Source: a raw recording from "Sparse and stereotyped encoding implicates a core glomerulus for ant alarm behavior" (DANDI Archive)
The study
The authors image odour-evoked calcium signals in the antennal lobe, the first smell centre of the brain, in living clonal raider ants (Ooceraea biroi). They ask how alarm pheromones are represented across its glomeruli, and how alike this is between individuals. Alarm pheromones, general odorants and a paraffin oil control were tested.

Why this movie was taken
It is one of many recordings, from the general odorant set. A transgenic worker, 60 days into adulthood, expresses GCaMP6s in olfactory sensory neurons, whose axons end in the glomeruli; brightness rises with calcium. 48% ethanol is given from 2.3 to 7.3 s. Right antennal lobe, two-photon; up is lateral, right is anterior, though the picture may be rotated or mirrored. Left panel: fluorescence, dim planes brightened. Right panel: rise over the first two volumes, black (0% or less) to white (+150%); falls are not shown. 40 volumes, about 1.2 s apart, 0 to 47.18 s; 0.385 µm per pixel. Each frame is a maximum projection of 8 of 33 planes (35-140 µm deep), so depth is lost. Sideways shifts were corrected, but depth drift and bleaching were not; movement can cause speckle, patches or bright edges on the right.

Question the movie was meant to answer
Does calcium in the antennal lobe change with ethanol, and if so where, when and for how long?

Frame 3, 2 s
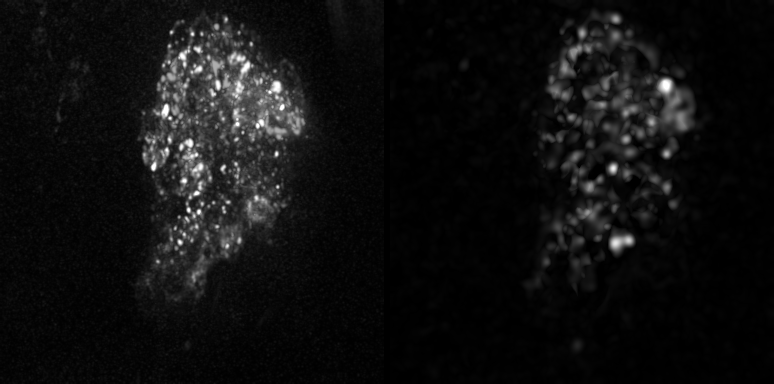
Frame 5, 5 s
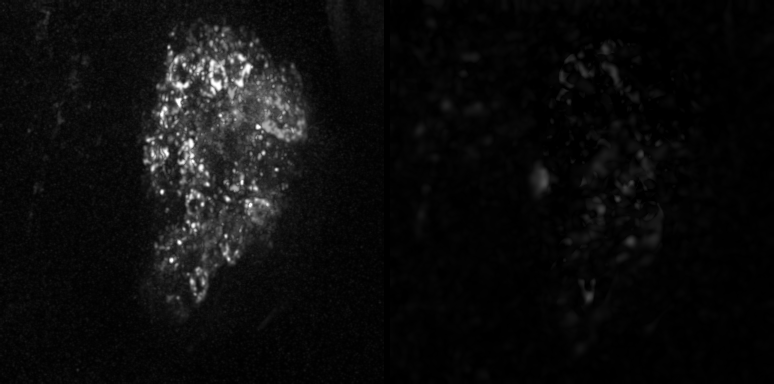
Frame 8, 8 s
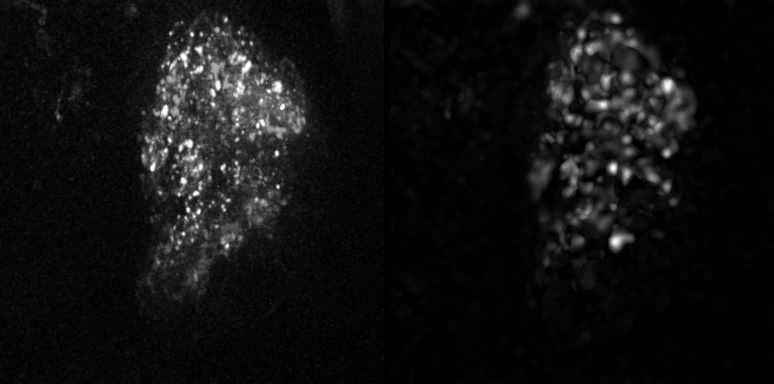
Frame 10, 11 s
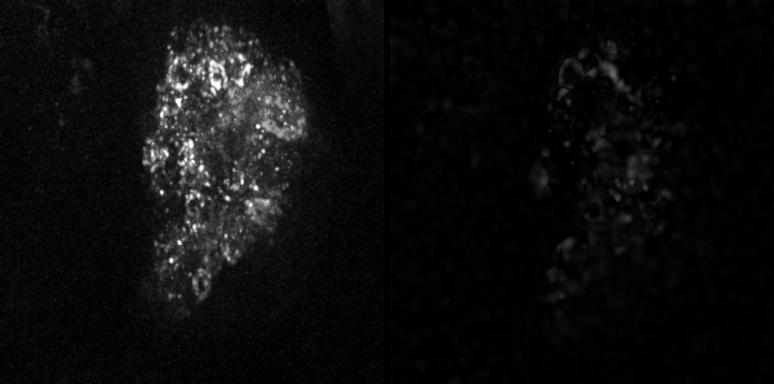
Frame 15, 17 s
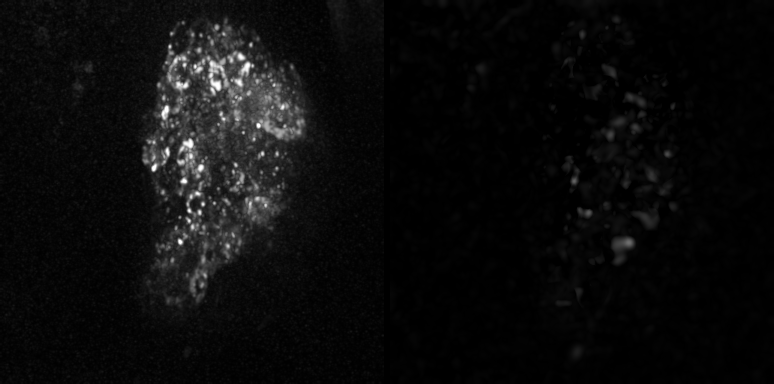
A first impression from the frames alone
A dim posterior-edge glomerulus starts late, keeps building through the ethanol pulse and outlasts it by several seconds. Seen: the patch is absent at 2-4 s, present at 5-7 s, strongest at 8 s, still visible at 10 and 11 s, faint at 12-15 s and gone by 16 s. It keeps its place in both views of the lobe, oval near rest and stretched into a wedge when displaced, as a real three-dimensional structure carried with the tissue would. It does not return in later displacements (25-27, 30-31, 34-36, 45-47 s). Inference: because it is visible in the displaced lobe at 8 and 10 s, it should also have been visible in the displaced lobe at 4 s had it been active. Its onset therefore falls between the 4 s and 5 s volumes, about 1-3 s after valve opening. Slow build-up and a tail of several seconds suggest sustained sensory input with little adaptation, slow odour arrival or clearance, or GCaMP6s decay. One trial with a two-volume baseline cannot separate these.

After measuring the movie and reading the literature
Ant glomerulus rises with ethanol, ordinary timing
In one ant, a small region at the back edge of the smell centre brightened in two of two ethanol trials and not in the one 3-hexanone trial; it rose no later than most other responding spots and faded over several seconds, but no odour-free trial was available to prove that ethanol itself was the cause.

No odour-free trial could be opened, so the cause is not fully tested. What is seen is sound: in one ant, a dim patch at the posterior edge of the antennal lobe brightens in two of two ethanol trials and in none of one 3-hexanone trial. The simplest reading is sensory axons of one glomerulus responding to ethanol.

In the main trial the patch reads 3-4% at frames 3-4, then 27-36% from 4.8 to 9.7 s, about half near 11 s and 2% by 15.7 s. In the second trial it also starts at frame 5, reaches 55% and leaves a longer, 6-17% tail.

The lobe moves throughout, and the picture is a projection of 8 of 33 planes, so a structure could slip into a sampled plane and look active. I therefore compared each patch frame with volumes in which the rest of the lobe looked most alike. All ten patch frames read 27-55%, and all their matches 0-3.7%. Movement or projection alone is thus unlikely, though single planes would settle it. The left panel is too noisy to help, and large motion signals do occur elsewhere.

The timing interpretation is weaker. The patch follows the listed valve time by 1-3 s, but 8 of 10 other bright spots in the same ant's other trials first rise clearly at frame 5 too, and the remaining two later. Some comparison spots had noisy baselines and early motion signals, and none came from the main trial. The sister study treats frames 1-5 as pre-response baseline, and the record places odour after 3 s. 'Keeps building' is not secure: 88% of maximum is reached at once. The tail is real, but a delayed 5 s pulse with a 3-4 s decay explains over 90% of the variance in both trials. Separate decay fits gave 2.4 and 5.0 s, so kinetics are loose, and adaptation, clearance and indicator decay remain untested.

No counterpart was seen in three other ants, but that search was weak. The claim covers one ant only.

The nearest paper opened, PMC11265976, reports ethanol-responsive glomeruli with the same method but plots alarm glomeruli that ethanol did not activate. Multi-second returns to baseline are known in another ant. The dataset's own paper could not be read. What remains new is a location and a time course, not a new kind of response. Tracking this glomerulus in single planes over ethanol and paraffin oil trials is the deciding test.

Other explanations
1. Airflow, valve or solvent response rather than ethanol, 11%. For: no blank movie. Against: absent in 1 of 1 3-hexanone trial through the same kind of delivery; the sister study's protocol screened each ant with paraffin oil, though I cannot confirm this for this ant.
2. Depth movement or sampling artefact (8 of 33 planes, 15 µm apart, so a small glomerulus could enter a sampled plane), 4%. For: strong movement; the projection hides depth. Against: 10 of 10 patch frames against matched states, two different lobe positions, same onset in two trials.
3. A genuinely unusual slow or non-adapting receptor channel, 2%. For: plateau through the pulse. Against: onset shared with 8 of 10 other spots; ordinary lag and decay fit; Orco driver makes an ionotropic-receptor class unlikely (inference).
4. Spontaneous activity, 1%. Two trials start at the same volume and no similar event recurs in either. The O. biroi preprint concerns pupae (abstract only).

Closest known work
Nearest opened: PMC11265976. Same species, indicator, odorants and method. Same: ethanol activates glomeruli; frames 1-5 are baseline 'before calcium responses were typically detected', after a 3 s delay. Differs: its traces are for six alarm glomeruli, none activated by ethanol. Its responder rule (mean of frames 9-14 at least 20%) would give about 13% and 20% here, mean about 16%, computed from a check, so this brief response might miss that rule; the processing differs.
PMC2841603 (opened): Camponotus fellah projection neurons. Same: mostly phasic-tonic responses with return over several seconds, some peaking after the pulse. Differs: species, dye, cell type, 1 s pulses, no ethanol.
PMC3499765 (opened): adaptation to long pulses depends on receptor type. Differs: fly, spikes.
Left as new: only the location and time course of this one ethanol-responsive patch in one ant.

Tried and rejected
- Sideways drift: whole-lobe residual shifts at most 0.5 px.
- Posterior-edge search in other ants: 6.2%, 3.0% and 18.9%; the last is at the upper end of the range searched and below its own late null of 33.6%. Late nulls in this search were unstable (1.6-78.2%), so it is weak evidence.
- The first 3-hexanone edge search gave local maxima of 30-57%. These occur in displaced frames, also long after odour (57% at 24 s), and vanish with the locally registered ROI.
- A 14% ROI value at frames 21-22 of rec_15998634 falls in a large displacement (lobe corr 0.76). Not counted.
- Left-panel confirmation: in the second trial only 1.02-1.15-fold at frames 5-9, within noise. Not usable.

